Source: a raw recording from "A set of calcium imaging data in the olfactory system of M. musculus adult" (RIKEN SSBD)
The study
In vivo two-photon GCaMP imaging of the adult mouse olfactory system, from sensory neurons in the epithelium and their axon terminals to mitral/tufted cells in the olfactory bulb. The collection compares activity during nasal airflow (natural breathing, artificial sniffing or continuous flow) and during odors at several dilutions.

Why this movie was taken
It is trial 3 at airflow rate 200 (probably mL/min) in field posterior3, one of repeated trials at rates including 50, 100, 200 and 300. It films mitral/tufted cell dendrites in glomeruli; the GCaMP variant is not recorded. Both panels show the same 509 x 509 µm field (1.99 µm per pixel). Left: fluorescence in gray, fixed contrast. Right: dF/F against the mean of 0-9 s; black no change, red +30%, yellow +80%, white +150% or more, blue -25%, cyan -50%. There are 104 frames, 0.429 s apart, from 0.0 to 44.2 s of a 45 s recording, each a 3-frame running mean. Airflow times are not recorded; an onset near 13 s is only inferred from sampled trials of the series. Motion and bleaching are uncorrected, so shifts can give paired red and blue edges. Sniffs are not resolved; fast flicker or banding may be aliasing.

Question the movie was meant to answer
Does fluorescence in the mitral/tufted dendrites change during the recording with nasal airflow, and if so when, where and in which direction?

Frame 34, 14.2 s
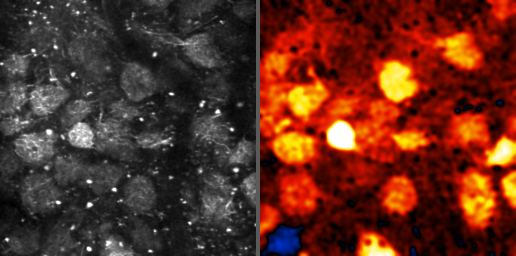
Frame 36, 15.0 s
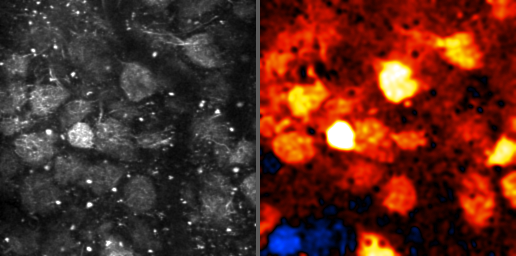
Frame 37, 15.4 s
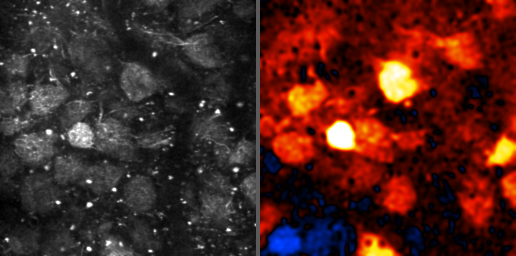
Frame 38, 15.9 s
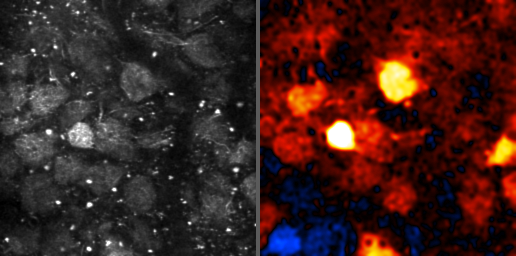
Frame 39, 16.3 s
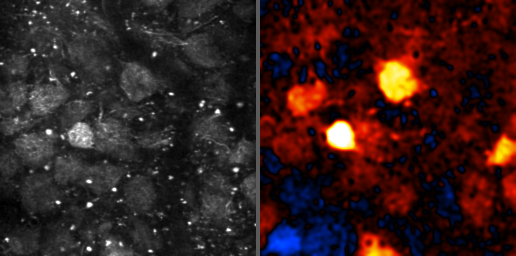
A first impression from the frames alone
Suppression to a flat floor, followed by return above baseline and renewed bursts. Frames: this glomerulus fluctuates before onset (up at 3.4 and 7.3 s, down at 8.6 s). It falls from 14.2 s and stays near a constant low level through about 24 s while excitation elsewhere shrinks several-fold. It recovers slowly, passes baseline by 29.2 s and bursts at 32.6-33.0 s and again near 35-37 s. Inference: its ongoing activity is nearly silenced, so the flat level could be a floor effect. The raised aftermath could be rebound, disinhibition or stronger sensory drive.

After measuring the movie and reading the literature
Airflow silences one bursting glomerulus, which then overshoots
Blowing air through a mouse's nose stopped the spontaneous calcium bursts in one cluster of olfactory output-neuron dendrites for about ten seconds, and afterwards the cluster rose above its starting level, in 6 of 6 trials examined (only slightly in the trial with the weakest flow).

What causes the suppression cannot be tested in these recordings, and the link between depth of suppression and later overshoot did not hold up clearly. What is seen is narrower: one glomerulus, in 6 of 6 trials, stops fluctuating during airflow.

Before air arrives, calcium in the mitral and tufted dendrites of the lower-left glomerulus wanders by about 5%, independently of other glomeruli. Near 13 s much of the field brightens, but this glomerulus falls. In the main trial it reaches -31% at 15.0 s, stays between -31 and -34% to 23.6 s, climbs past baseline near 28.5 s and peaks at +30% at 33.0 s.

The plateau is quiet beyond noise. Variance shared by two halves of the glomerulus drops from 21-47 to below 1 squared percent and returns. Frame averaging did not produce this: every third frame gives the same result. Clipping, local background and drift do not explain it either. Among 17 other glomerular regions none collapses comparably; 15 have equal or higher mean fluctuation in flow, and the strongest single-trial reduction is to 0.44 of pre-flow, against about 0.07-0.20 here.

The first reader was right that ongoing bursts are nearly silenced. A plain floor effect is not enough. The drop deepens with flow rate, from -24% at 50 to -37% at 300, also after background subtraction, and at 50 the signal is flat above its lowest level. The plateau itself levels off from 200 to 300, so saturation there remains possible. Single trials at three of four rates, unknown trial order and varying baselines limit this grading.

The late rise is real, +7 to +26% at 29-37 s in 6 of 6 trials. But 6 of 17 other glomeruli also rise above +5% in every trial, some of them strongly excited by air, and response during flow does not predict late level (rho 0.10). Overshoot correlates with depth (r=-0.87), but little of this remains once rate is removed. A shared change after airflow is better supported than rebound.

Inhibition from excited glomeruli and loss of glutamate drive both remain open; the latter accompanied nearly all suppressive calcium responses to odours in one study (PMC8059884).

Nearest among the papers opened, PMC6597857 imaged suppression by clean air in single tufted and mitral cells. What is left as new is a sustained, repeatable whole-glomerulus version over several flow rates. The probable source, Iwata and colleagues 2017, is cited for airflow responses in these dendrites but could not be read, so it may already show this.

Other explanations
1. Imaging or processing artefact: about 2%. Against: sub-pixel drift, no ROI clipping, survival with every third frame and after local background subtraction, six repeats, return above baseline. Puncta do change by up to about 4-5% within a trial, far less than the 24-37% fall.

2. Lateral or feed-forward inhibition from airflow-excited glomeruli: about 50%, mechanism untested. For: coincident onset, deeper at rates that excite more strongly. Against: suppression stays flat while excitation decays, and most neighbours are not suppressed like this.

3. Withdrawal of sensory or glutamate drive: about 40%, untested. For: PMC8059884 finds suppressive calcium nearly always paired with reduced glutamate. Against: spontaneous bulb firing survives nerve block in rat (PMC3166066).

4. Late rise is rebound from inhibition: about 25%. For: late peak (about 32 s), 6 of 6. Against: 6 of 17 other glomeruli (a, b, f, g, j, p) are also above +5% at 29-37 s in 6 of 6 trials, including strongly excited ones (a, j); across the 17, flow response does not predict late level (rho 0.10, p=0.69); depth does not predict overshoot clearly once rate is removed. A shared post-flow rise or disinhibition (about 55%) is better supported; renewed sensory drive or slow drift about 20%.

5. Chance quiet spell: excluded by 6 of 6 repeats and the sliding-window test.

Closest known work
Nearest paper opened: PMC6597857. GCaMP6f in mitral and superficial tufted cells; suppression by inhaling clean air alone in 21 of 231 superficial tufted and 2 of 89 mitral cells. Same: odour-free airflow lowers ongoing output-cell calcium. Left as new: a ten-second flat plateau in a whole glomerulus, repeated over four flow rates, with a later overshoot.

PMC8059884 (opened): suppressive M/T calcium nearly always matched by reduced glutamate; odours, so a candidate cause only.

PMC3027679 (opened): deodorised nasal airflow on/off and flow rate change M/T firing in rat, with a lower mean rate at low flow; single units. This kind of silencing was not seen in the passages read.

PMC7378796 (opened): faster sniffing tends to depolarise tufted and hyperpolarise mitral cells in awake mice (cited there).

PMC3166066 (opened): spontaneous bulb firing survives nerve block.

PMC13116878 (opened): glomerulus-specific basal activity, partly airflow driven, allowing graded decreases.

PMC6474342 (selective inhibition among glomeruli) and PMC5830510 (inhalation frequency): tried, not available.

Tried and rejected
A first automatic mask for the neighbour at x about 70, y about 235 spread over the field (64612 px) and was replaced by a hand-drawn circle. That neighbour is suppressed at 200-300 (-13 to -19%) but not at 50-100, and its late level runs from +20 to -11%, so it does not share the pattern.

Rejected: overshoot as a function of suppression depth (partial r -0.02 to -0.58, n=6). Rejected: an earlier count that 16 of 17 other glomeruli had equal or higher SD in flow; it is 15 of 17.

Pre-flow coupling to other glomeruli is near zero (r -0.14 to +0.22), so the bursts are not field-wide; after flow it is more positive for several (up to 0.47), in keeping with a shared late trend.

Not possible: onset latency against excitation (0.43 s frames, 3-frame mean), no-flow controls, trial order, glutamate or GABA tests.

